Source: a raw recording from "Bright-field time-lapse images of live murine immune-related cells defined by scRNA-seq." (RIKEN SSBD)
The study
The depositors filmed single live mouse cells without labels, then isolated each with an automated cell picker and assigned its type by single-cell RNA sequencing. One set covers three cell lines (T cell, leukemia, hematopoietic progenitor), apparently imaged as a mixture (inferred from the file name); another covers primary blood CD4+ T, CD8+ T and B cells.

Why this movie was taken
It is one of many single-cell recordings pairing label-free images with a sequencing-defined type. This cell was assigned to the hematopoietic progenitor line. No treatment, stimulus or control is recorded; medium, temperature and substrate are unknown. Bright field, Nikon Ti2-E inverted microscope, 20x objective, one focal plane. Grey level is optical contrast and depends on focus; it is not a reporter. 30 frames, 1 min apart, 0 to 29 min. The field is a 32 x 32 µm crop, enlarged 4x (0.08 µm per pixel as shown; original 0.32 µm), with fixed contrast and no averaging. The crop appears re-centred on the cell in each frame (inferred), so travel across the dish cannot be read.

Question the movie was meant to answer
What do the outline, surface and internal texture of this unlabelled cell look like over 29 min, and do they change?

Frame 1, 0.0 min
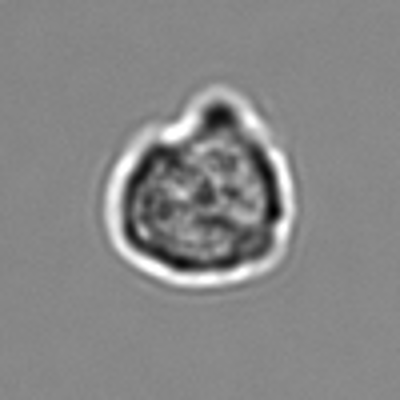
This is a single mouse blood-progenitor-type cell, assigned by sequencing to the hematopoietic progenitor line and living unlabelled in suspension or loosely attached. Such cells typically have a large nucleus with one or more nucleoli, a thin cytoplasm with mitochondria and vesicles, and an actomyosin cortex beneath a folded plasma membrane. Cortical tension rounds the cell up. Where the cortex weakens or detaches, pressure pushes out a bleb, and where actin polymerises against the membrane, a ruffle, lamellipodium or uropod-like knob can form. No stimulus is recorded, so the movie probes the cell's spontaneous behaviour: whether its surface and interior remodel within half an hour.

The cell now looks intact and already polarised in outline. Its body is about 12 µm across and smoothly rounded on most sides, but one pole carries a blunt protrusion roughly 3 µm wide with a concave shoulder beside it. A smaller notch interrupts the opposite flank. One frame cannot tell whether the protrusion is a bleb, an actin-driven front or a trailing uropod. The interior is coarsely mottled, consistent with organelles and chromatin or nucleoli, but no nuclear boundary can be traced with confidence. The sharp, continuous edge suggests an intact membrane, though viability is not tested here.

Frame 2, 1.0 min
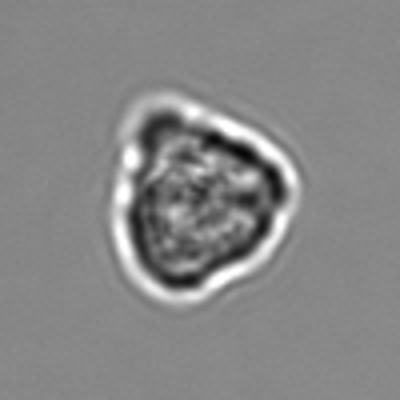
The cell has mainly turned as a whole within this minute, carrying its protrusion with it, so the knob is a standing feature of one pole rather than a passing bump. The interior mottling keeps its pattern and has rotated by about 45°. The outline, including the knob, the corners and the long straightened flank, has turned by nearly the same angle. A loosely held body rolling or pivoting in the plane of the dish would do this, and so would a cell that turns as it crawls; travel cannot be read here.

A smaller part of the change is real reshaping. The protrusion has broadened from about 4 to 5.5 µm, its tip is blunter, and the deep concave shoulder beside it has become much shallower, so cytoplasm has probably widened its neck. The body looks slightly more triangular. Local actomyosin contraction or actin-driven spreading could each do this. A bleb that retracted and was replaced is less likely, because the protrusion stays at the same place on the body, although blebs in other cells expand in 10–30 s and retract over 1–2 min (PMC4632591), faster than this sampling can follow well. The continuous edge shows no sign of rupture.

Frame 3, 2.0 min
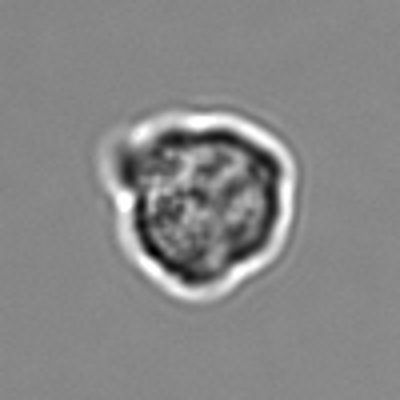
The cell is pulling its body back toward a rounder shape while keeping one protrusion at the same pole, probably because cortical tension is restored everywhere except at that weaker or actin-rich patch. The triangular outline of the last minute has shortened into a compact, gently faceted one, and the long straight flank beside the protrusion now bows outward.

The cell has turned again by about 25°: the interior mottling, the outline and the protrusion all moved that way together, the protrusion by about 30°. It therefore did not travel noticeably along the cortex. Over two minutes the body has turned by about 70° with the protrusion still on the same part of it, which makes a lasting weak or specialised patch, perhaps a small uropod, more likely than unrelated blebs at random sites. It is now a low, faint-edged lobe set off by sharp shoulders. A bleb at a constricted base or a thin ruffle would both fit, and part of it may lie outside the focal plane. The mottling keeps enough of its pattern to be followed, so the interior is not being strongly stirred.

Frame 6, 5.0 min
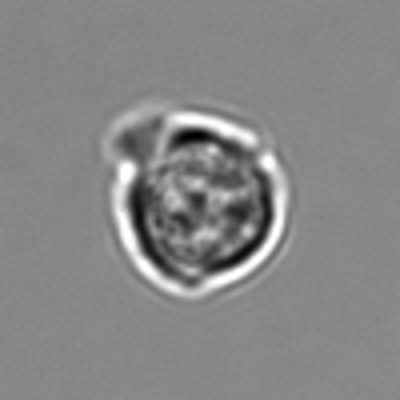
The cell is enlarging one persistent protrusion while the rest of its cortex makes smaller, shorter-lived adjustments. The lobe rose from about 1.8 to 2.4 µm by 3 min, lengthened along the body by 4 min, then spread outward as a broad flap about 6 µm wide. The body did not turn at 3 min and then turned back by about 30° by 5 min, carrying the lobe with it, so the lobe stays at its pole. Its pale, smooth interior lacks the body's granules, so cytoplasm probably filled it while organelles were held back.

A thin line now crosses the base. It could be old cortex left behind as membrane lifted off in a bleb, or the body's edge beside a thin actin-rich sheet. A protrusion kept at one place for five minutes outlasts a typical bleb cycle of one to two and a half minutes in other cells (PMC4632591), though successive blebs at one weak site remain possible beside a lamella or uropod.

Elsewhere, the earlier indentation smoothed out by 3 min. A corner pushed out on the flank away from the lobe at 4 min has now pulled back, a faint-edged stretch beside it has become a small gap, and a new point has formed at the end opposite the lobe. Such local reversals suggest shifting contractility.

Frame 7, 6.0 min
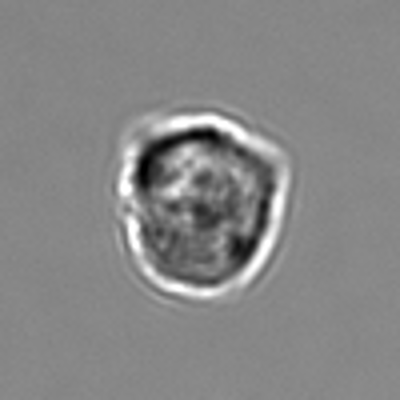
The cell has withdrawn most of its large lobe within one minute, so the protrusion that grew over several minutes was reversible. Only a faint fringe remains outside that shoulder. The line across the lobe's base is gone, and a continuous body edge now rounds the corner. If the lobe was a bleb, actin and myosin probably reassembled beneath its membrane and pulled it in. If it was a thin ruffle, its actin could have disassembled or the sheet folded back.

The body has probably turned too, by about 30° in the same direction as in the last two minutes, although the interior match to the previous minute is weaker than before. Some tilt out of the plane may therefore have helped hide the lobe, and its fast loss does not settle the mechanism.

The rest of the surface changed as well. The point opposite the lobe flattened into a smooth curve, and a blunt corner pushed out on the side that had held the faint-edged gap. Cytoplasm squeezed from the lobe may have helped fill that corner, though local cortical weakening would also explain it. A small new break in the outline lies just beyond the fringe.

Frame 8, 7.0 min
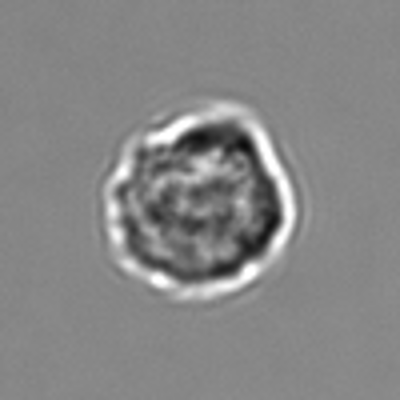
The cell has not simply settled after pulling in its lobe: its short axis has broadened by about 1 µm, giving a nearly isodiametric, many-cornered shape with no large lobe regrown. Smooth flank has become finely scalloped, with small undulations about 2 µm apart, on the side that held the break and toward the base of the body. These are probably membrane folds or tiny blebs over unevenly contracting cortex. Membrane left slack by the retracted lobe could supply them, but focus may exaggerate the beading.

Two blunt corners now flank one long, straight side, and a shallow step cuts the outline. The break, the blunt corner and the thick peripheral band near the old lobe could all have moved about 35–45° the same way, and the interior mottling fits a turn of about 36° in that direction, so the body has probably turned again. If it also turned by about 30° a minute ago, the lobe's old site now lies beneath the faint-edged corner above the thick band, so that pole may still stand out slightly. The turn would not explain the scalloping or broadening, which point to real surface remodelling.

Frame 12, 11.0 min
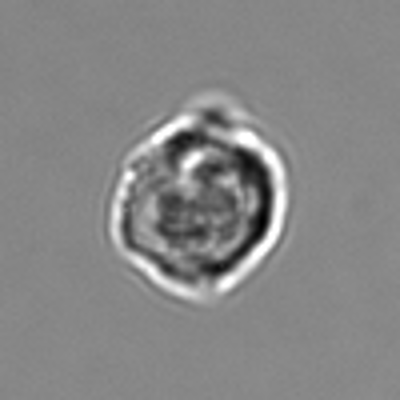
The cell has started a second cycle of protrusion, so the lobe it pulled in at 6 min was not a one-off. The surface folds came first and were short-lived: scalloping spread around most of the outline at 8 min, then by 9 min the flanks drew smooth and straight, leaving a broad cap between two notches. From that cap a faint, smooth bulge emerged at 10 min. It is now a lobe about 5 µm wide and 2 µm tall, while the body has narrowed slightly. Allowing for the turning of the body, the new lobe lies close to where the first one was, so one pole probably stays weak or specialised through the quiet phase.

Contraction of the flanks probably raised pressure and pushed cytoplasm through that cortex, with the folds supplying spare membrane. A thin line again crosses the lobe's base, as in the first lobe. It fits retained cortex under a bleb, but actin-driven spreading remains possible. The pole opposite now has a small faint-edged gap.

The interior turned only slowly and kept a recognisable pattern through these four minutes, so its contents are held in place rather than stirred. Within it, a rounded mottled region with a paler margin, possibly the nucleus, stands out better, topped by a sharply refractile arc near the lobe's base.

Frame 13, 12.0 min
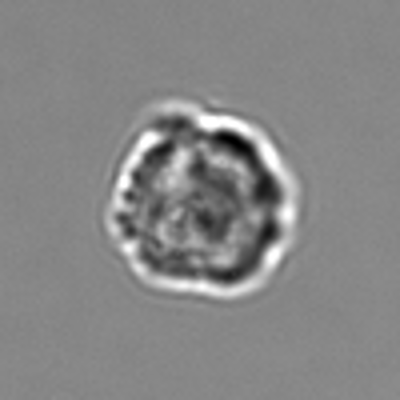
The cell is beginning to flatten its second lobe and merge it back into the body, but has not fully withdrawn it as it did the first. The lobe and its neighbouring shoulder, the beaded flank and the lower corners have all shifted by about 25–35° the same way, and the interior mottling has turned by a similar 27–30°. The whole body has therefore turned, and the lobe has stayed at its pole.

The turn does not explain the rest. The lobe is lower, down from about 2 to 1.5 µm, the line across its base has gone, and its interior now looks continuous with the body. If the line was retained cortex under a bleb, that layer may have been dismantled, letting cytoplasm move freely, though a change in tilt could also hide it.

Elsewhere, the smooth flank beyond the lobe has pushed out a blunt corner, the opposite flank has become more coarsely beaded, and the faint gap at the far pole has closed. The body has widened by about 1 µm, which fits relaxing flank tension, with slack membrane folding again. The refractile arc has blurred to a pale streak but keeps its place near the lobe's base, so it is probably a real structure, such as a vesicle or nuclear edge. The possible nuclear margin is less clear.

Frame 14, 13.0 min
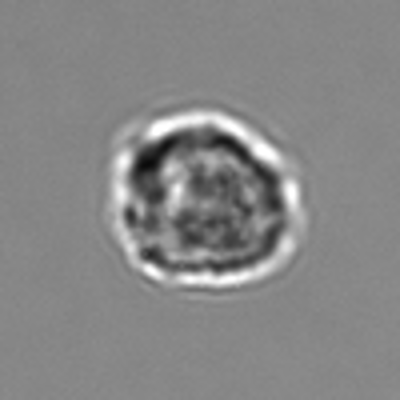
The cell has now almost completed its second cycle, lowering the lobe to a faint fringe about three minutes after it emerged at 10 min. The interior and outline have turned by a further 16–27°, and the fringe has moved with them, so it sits at the lobe's own site on the body and is what remains of the lobe rather than a separate flap. It is about 3 µm wide and 1 µm high, beside a small break and a thick peripheral band. It may be residual membrane or a pole that never fully withdrew, and part of it may be out of focus. The cap beside it is closed by a smooth, continuous edge.

The body has shortened by about 1 µm along the lobe axis, with little change across it. The beaded flank is smoother, with one or two spots left, and the dent at the far pole has nearly gone. Renewed cortical tension over a rebuilt actomyosin layer would explain both the withdrawal and the smoothing. The opposite flank keeps a blunt corner with a faint-edged step, so tension is probably still uneven.

Inside, a rounded mottled region about 7–8 µm across again shows a paler margin, and its texture matches that seen at 10 min once the turn is allowed for. This strengthens the possible nucleus reading.

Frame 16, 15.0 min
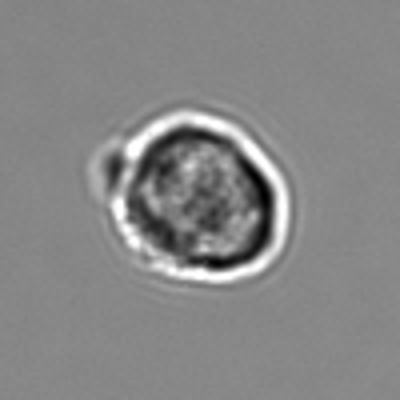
The cell has pushed its old pole out again, after briefly extending at several sites at once. At 14 min, a broad bulge swelled beyond a sharp notch on one flank and a faint cap stood on the opposite side, while the fringe left at 13 min lifted into a small flap. By 15 min only the flap had grown, into a faint-edged lobe about 5 µm wide and 2 µm tall outside a continuous body edge. The fringe, the flap and this lobe keep roughly the same place on the turning body, near the site of the second lobe, so this is probably renewed extension of one lasting pole that had been lowered but never lost.

The losing bulge had a textured interior, so organelles may have entered it, and its flank is now beaded, which fits slack membrane folding after retraction. The remaining surface is smooth and rounder, about 1 µm narrower. Contraction there probably raised pressure and drove cytoplasm through the weakest cortex, as in a bleb, though an actin-rich ruffle or a uropod being squeezed out remains possible. The lobe's last 10–20° of shift is probably turning of the body, though the interior match is weak in this last minute.

The rounded mottled region persists, but its margin is less distinct than at 14 min.

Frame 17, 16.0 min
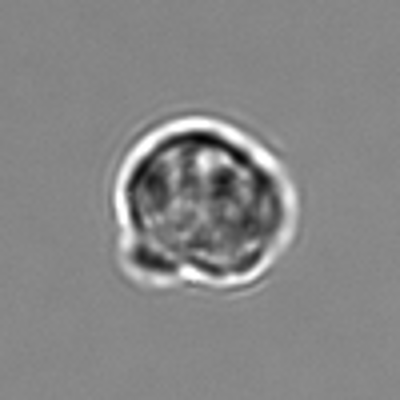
The cell has probably switched protrusion sites: the lobe is gone from its former shoulder, which now carries a smooth, continuous edge, and a new bulge about 4 µm wide stands on the flank that was beaded a minute ago, roughly 60° further round. A turn in the plane would have to carry the whole body along. The long straight flank opposite has hardly moved, and what can be recognised of the interior fits a net turn of only about 10° since 14 min, so retraction plus a fresh outflow fits better. The interior match to the previous minute is poor, so some tilt is likely, and a lobe travelling along the cortex remains possible.

The beading may therefore have marked spare membrane over a weak, unevenly attached cortex, ready to be pushed out. The new lobe is smooth inside and set off by a sharp notch on one side. A thin line separates it from the mottled body, as expected if cortex or organelles were held back, though an actin-rich sheet is not excluded.

On the side away from the lobe, the edge has become fainter and bows out beyond an inner line, perhaps a second shallow bulge or a tilt. The interior is coarser than a minute ago.

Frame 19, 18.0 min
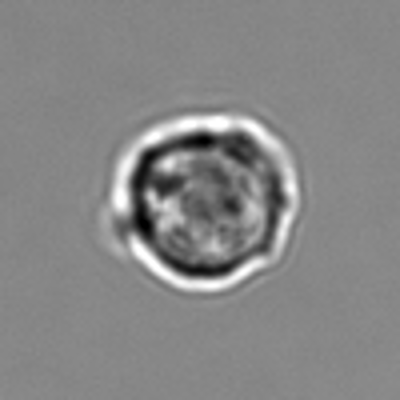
The cell has drawn in the lobe seen at 16 min over about two minutes, repeating the sequence of its second cycle. At 17 min the lobe had shrunk to a blunt corner, the line across its base was lost, and mottled cytoplasm reached into it. By 18 min a smooth, continuous edge closed over the site. This order fits a bleb whose old cortex breaks down while a new actomyosin layer forms under the membrane and contracts, but a collapsing actin sheet could look similar. The body turned by only about 20° to 17 min, so turning does not account for the loss.

Activity is probably returning to the earlier pole. The interior pattern of 14 min is recognisable again at 17 min after a net turn of about 30°, and a faint fringe had by then appeared where that turn would put the flap of 14 min. At 18 min a fringe about 4 µm wide still stands there, outside a small break in the edge. The side lobe was therefore probably a brief excursion from one persisting weak or specialised pole. On the opposite side, a shallow bulge with dark texture beneath it and a stepped notch have appeared, and the edge nearby is lightly beaded. The body is rounder overall, and the possible nucleus again shows a paler margin.

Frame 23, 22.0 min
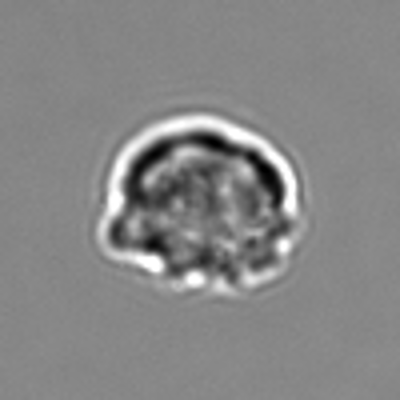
The cell has shifted from one lobe at a time to a lopsided state: one half is a smooth, taut-looking cap, while the other is crumpled into small lobes and folds. The fringe left open at 18 min proved to be a persisting flap, which darkened and sharpened. By 20 min it joined the body through a wide neck, and by 21 min it was a broad shoulder filled with mottled cytoplasm. The cell did not withdraw it this time, and it remains beside a sharp notch.

The crumpling came late and fast. The flank beyond the lobe was lightly beaded at 19–20 min, but only at 22 min did beads, gaps and notches break up the whole base and far flank. Uneven actomyosin attachment there, with slack membrane folding or blebbing, would explain this; actin ruffles or a tilt could also contribute.

The body kept turning slowly while this happened, by about 10–15° in each minute to 20 min, then by about 10° the other way in the last minute. The mottled interior, a dark patch near the flap and the flap itself moved the same way to 20 min, so the flap kept its place on the cell. The possible nuclear margin, clear at 19 min, is now lost.

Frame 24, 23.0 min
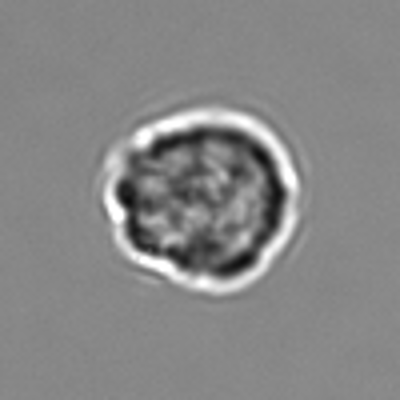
The cell has lost its lopsided look within a minute, rounding up as the crumpled half regains a smooth, continuous edge. The gaps and small lobes along the base and far flank have closed, leaving gentle facets. The shoulder that outlasted its neighbours at 22 min has now largely merged into the body, so it was delayed in withdrawing rather than permanent.

Overall size has barely changed, so the surface was probably smoothed by renewed cortical tension and membrane reattachment over an actomyosin layer. The interior pattern, which could be followed in the last minute, now matches no in-plane turn of the earlier one. A tilt or tumble out of the plane may therefore have brought a smoother side into view and exaggerated the recovery, even though two marks at the base, a shallow indentation and a small bright spot, lie near their former positions.

One site remains unsettled: above the old shoulder, a faint-edged bulge sits beside a break, with a dark patch next to it. It may be a new flap or a remnant of the shoulder. The interior is evenly mottled, with no clear nuclear margin.

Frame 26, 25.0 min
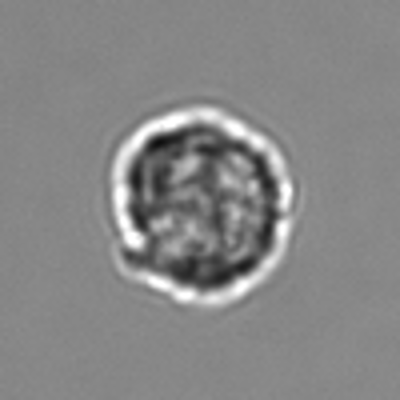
The cell has resumed its cycle of closing one protrusion and opening another, so the rounding at 23 min was a pause rather than an end to cortical activity. The unsettled bulge above the old shoulder became a blunt corner with a continuous edge at 24 min, then merged into a smooth, curved flank by 25 min. It was therefore probably a small protrusion being drawn in as cortex re-formed beneath its membrane.

Meanwhile, the cell became many-cornered at 24 min, with a broad, faint-edged cap at the base. By 25 min a new faint-edged lobe about 3 µm wide and 1 µm high had opened between that cap and the smoothed flank, beside a sharp notch. An in-plane turn would have had to exceed 50° to bring the old corner or the cap to this site, and nothing in the outline or interior supports that. Local cortical weakening and outflow fit better, though an actin ruffle remains possible. The interior pattern is poorly matched across this minute, so a tilt may have brought part of the lobe into view.

The lobe's dark content joins the body without a basal line, so organelles may have entered it, unless focus causes the shading.

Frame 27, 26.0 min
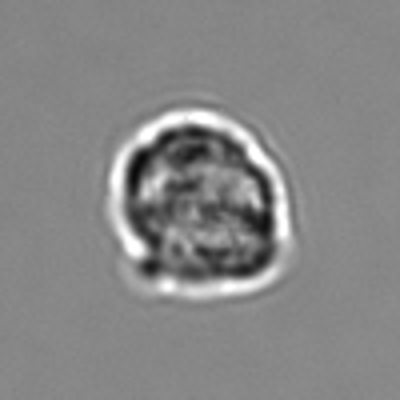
The cell is keeping its new lobe while drawing in the basal cap beside it, so the cortex is probably tightening across the base faster than at the lobe. The rounded cap has flattened into a nearly straight edge, and the body has shortened by about 1 µm along that axis with no gain in width. At the far end of the flattened base, a blunt, faint-edged corner has pushed out, perhaps holding cytoplasm displaced from the cap.

The lobe now looks paler and slightly wider, about 3.5 µm, and dark material remains only as a compact spot at its neck. Organelles may have been drawn back or held there, or the lobe may have thinned, although a tilt could also pale it. The lobe's notch and the gap on the opposite flank both shifted toward the base, in opposite senses round the body. A single in-plane roll cannot produce that. Local reshaping can, and so could a tilt, which would move marks on both flanks toward the same end. The interior pattern is poorly matched to the previous minute, so some tilt is likely.

Shallow dents now interrupt both upper shoulders, and no nuclear margin is clear.

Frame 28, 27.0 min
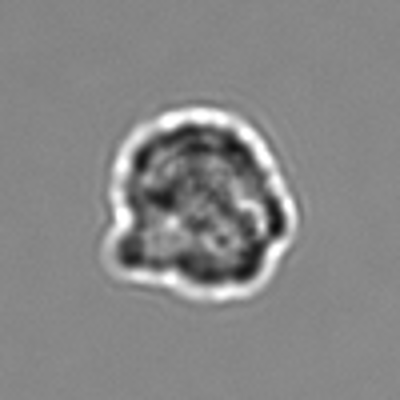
The cell now holds its basal lobe and a new bulge at once, so its cortex is probably weak or actively extending at separate sites while tension smooths the far cap. The basal lobe has pushed out by a further 0.5–1 µm and gained a crisp, continuous edge between a deep notch and a shallower basal hollow. Dark material now fills it, so the pale state at 26 min was brief: cytoplasm with organelles may have flowed in, although refocusing could also darken it.

The whole body turned by about 15° in this minute: the interior pattern, the outline, the basal lobe and the corner at the far end of the base all moved that way together. That corner is therefore still present, now blunt and continuous-edged. The sharper bulge on the opposite flank, set off from it by a concave step, is a new outflow rather than the old corner displaced. A refractile arc lines its inner side, perhaps old cortex left behind by a bleb, but a vesicle or nuclear margin could look alike.

The dents in the upper shoulders have largely smoothed out, and the body widened by about 1 µm without shortening, fitting local outflow more than whole-cell flattening.

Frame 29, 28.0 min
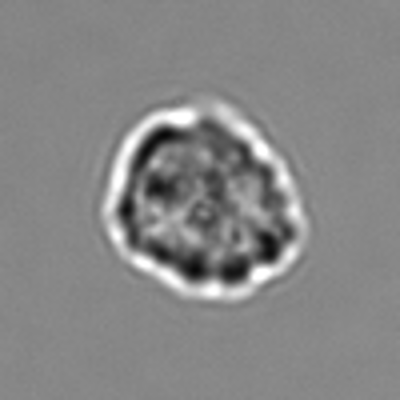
The cell has absorbed its basal lobe within a minute and begun to open a new site at the far cap, so cortical weakness has probably shifted again. The deep notch and basal hollow that framed the lobe are gone, and one continuous edge now runs through a blunt corner slightly higher on that flank. Because the flank also filled outward, the lobe probably merged by widening its neck as much as by being pulled in.

The opposite bulge has become a fainter-edged corner, its concave step is nearly smoothed out, and the refractile arc behind it is lost. That would fit retained cortex breaking down, but also a vesicle leaving focus.

The far cap, smooth a minute ago, now has a low, faint-edged peak and a break about 2 µm wide, with light beading along the adjoining flank. It could be a starting bleb, a ruffle or a tilt. A dark internal patch near the old lobe shifted only about 10°, arguing against a large in-plane roll. No nuclear margin is clear.

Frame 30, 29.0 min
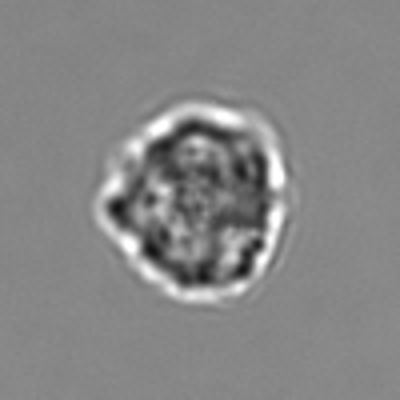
The cell has turned as a whole by about 35° within this minute and kept remodelling its edge, so much of the apparent shift of active sites is rotation. The interior pattern and the outline turn together, and the faint-edged shoulder now standing about 35° further round from the far cap is where that turn would carry the cap's low peak. Its break has closed, so that small protrusion persisted and was sealed rather than replaced.

The sharpened, dark-filled corner is new growth. The turn would have carried the blunt corner of the last minute up the flank, where the edge is now beaded with a small faint-edged gap. The point instead stands close to where the basal lobe of 27 min would now lie. A site that had just been absorbed has therefore probably pushed out again, by pressure through a still-weak cortex or by actin-driven extension. Elsewhere the faint corner opposite has turned toward the base and become smoother; the body as a whole is not narrower. No nuclear margin is clear.

Across 29 min, the cell repeatedly reshaped its surface without visible rupture or division. Because the body turns, protrusions that seemed to wander often stayed at, or returned to, one part of the cell. The force behind each protrusion remains unresolved.

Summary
This progenitor-line cell repeatedly deformed its surface and recovered while its body turned in the plane of the dish. Its rounded body probably reflects cortical actomyosin tension balanced against internal pressure, with membrane pushed out where the cortex weakens or actin polymerises. From 0 to 2 min the whole cell turned by about 70° with a knob fixed at one pole. That knob became a lobe about 2.5 µm tall by 5 min and sank to a fringe at 6 min, leaving a scalloped, broader body at 7 min. A second lobe emerged at 10 min, probably near the same pole, sank to a fringe by 13 min and pushed out again by 15 min. A lobe stood about 60° away at 16 min and was drawn in by 18 min, while a flap reappeared, probably at the earlier pole. A broad shoulder and crumpled half developed by 22 min, then largely smoothed at 23 min, perhaps helped by a tilt. New lobes followed at 25–28 min, and a pointed, dark-filled corner remained at 29 min, near the 27 min lobe's place on the body. The body stayed about 12–13 µm across, with no visible division or rupture. Blebs, actin-driven ruffles, a small uropod or a mixture could explain the lobes.

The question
The movie answers the question largely. The outline and surface change from minute to minute, between knobbed (0 min), scalloped (7 min), smooth with a separate flap (15 min), nearly round with one small lobe (25 min) and angular (29 min). Part of this is turning of the body by up to about 45° per minute. The rest, including lobe growth and loss, scalloping and the new bulge at 27 min, is reshaping that an in-plane turn cannot produce.

The internal texture is coarse and mottled, and for much of the movie it keeps its pattern while turning with the cell. It can be followed through 0–4, 7–14, 18–20 and 26–29 min, and the pattern of 14 min is recognisable again at 17 min. Rapid stirring of the contents is therefore unlikely in those stretches. A rounded, possibly nuclear region persists through about 10–15 min. The match is weak or lost at 4–6, 14–16, 17–18, 20–21 and 22–26 min, where tilt, focus and internal flow cannot be separated. Three other cells of this line in the same dataset also reshaped their outlines, one of them with a long-lasting knob, so the surface activity is not unique to this cell. Their interiors were mostly not trackable from minute to minute, so the steady texture seen here may not be general.

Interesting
1. A protrusive pole seems to outlast its lobes. Lobes at 0–5 min, 10–12 min and 13–15 min lie at nearly the same place once the turning is removed. Confidence is high within 0–4 min, moderate within 10–15 min, and low to moderate across 5–7 min, where the turn is less certain. It may be a uropod-like pole or a lasting weak patch. In other leukocytes a stable uropod depends on microtubules and carries ezrin, radixin and moesin proteins (PMC2808253), so imaging these proteins with a nuclear dye, with and without nocodazole, would test this.

2. A line crossed the bases of several lobes (5, 11 and 16 min) and was lost as they shrank or withdrew. It may be old cortex left beneath a bleb and then dismantled, as blebs in other cells degrade the old cortex while a new one forms (PMC12699424). Confidence is moderate for the sequence but low for the cause, since the lobe at 25 min lacked such a line. Confocal imaging of actin, myosin and membrane, with separate myosin II and Arp2/3 inhibition, would distinguish blebs from ruffles.

3. Beading sometimes preceded protrusion: the beaded flank at 15 min was followed by a lobe there at 16 min. Folds may store membrane or mark weak cortical attachment. Confidence is low, since the interior match is poor in that minute and beading also followed retraction. Fast imaging of membrane and ezrin reporters would test whether beading predicts lobe sites. Stress or early death could also drive the activity; annexin V, a viability dye and longer recording would test health.

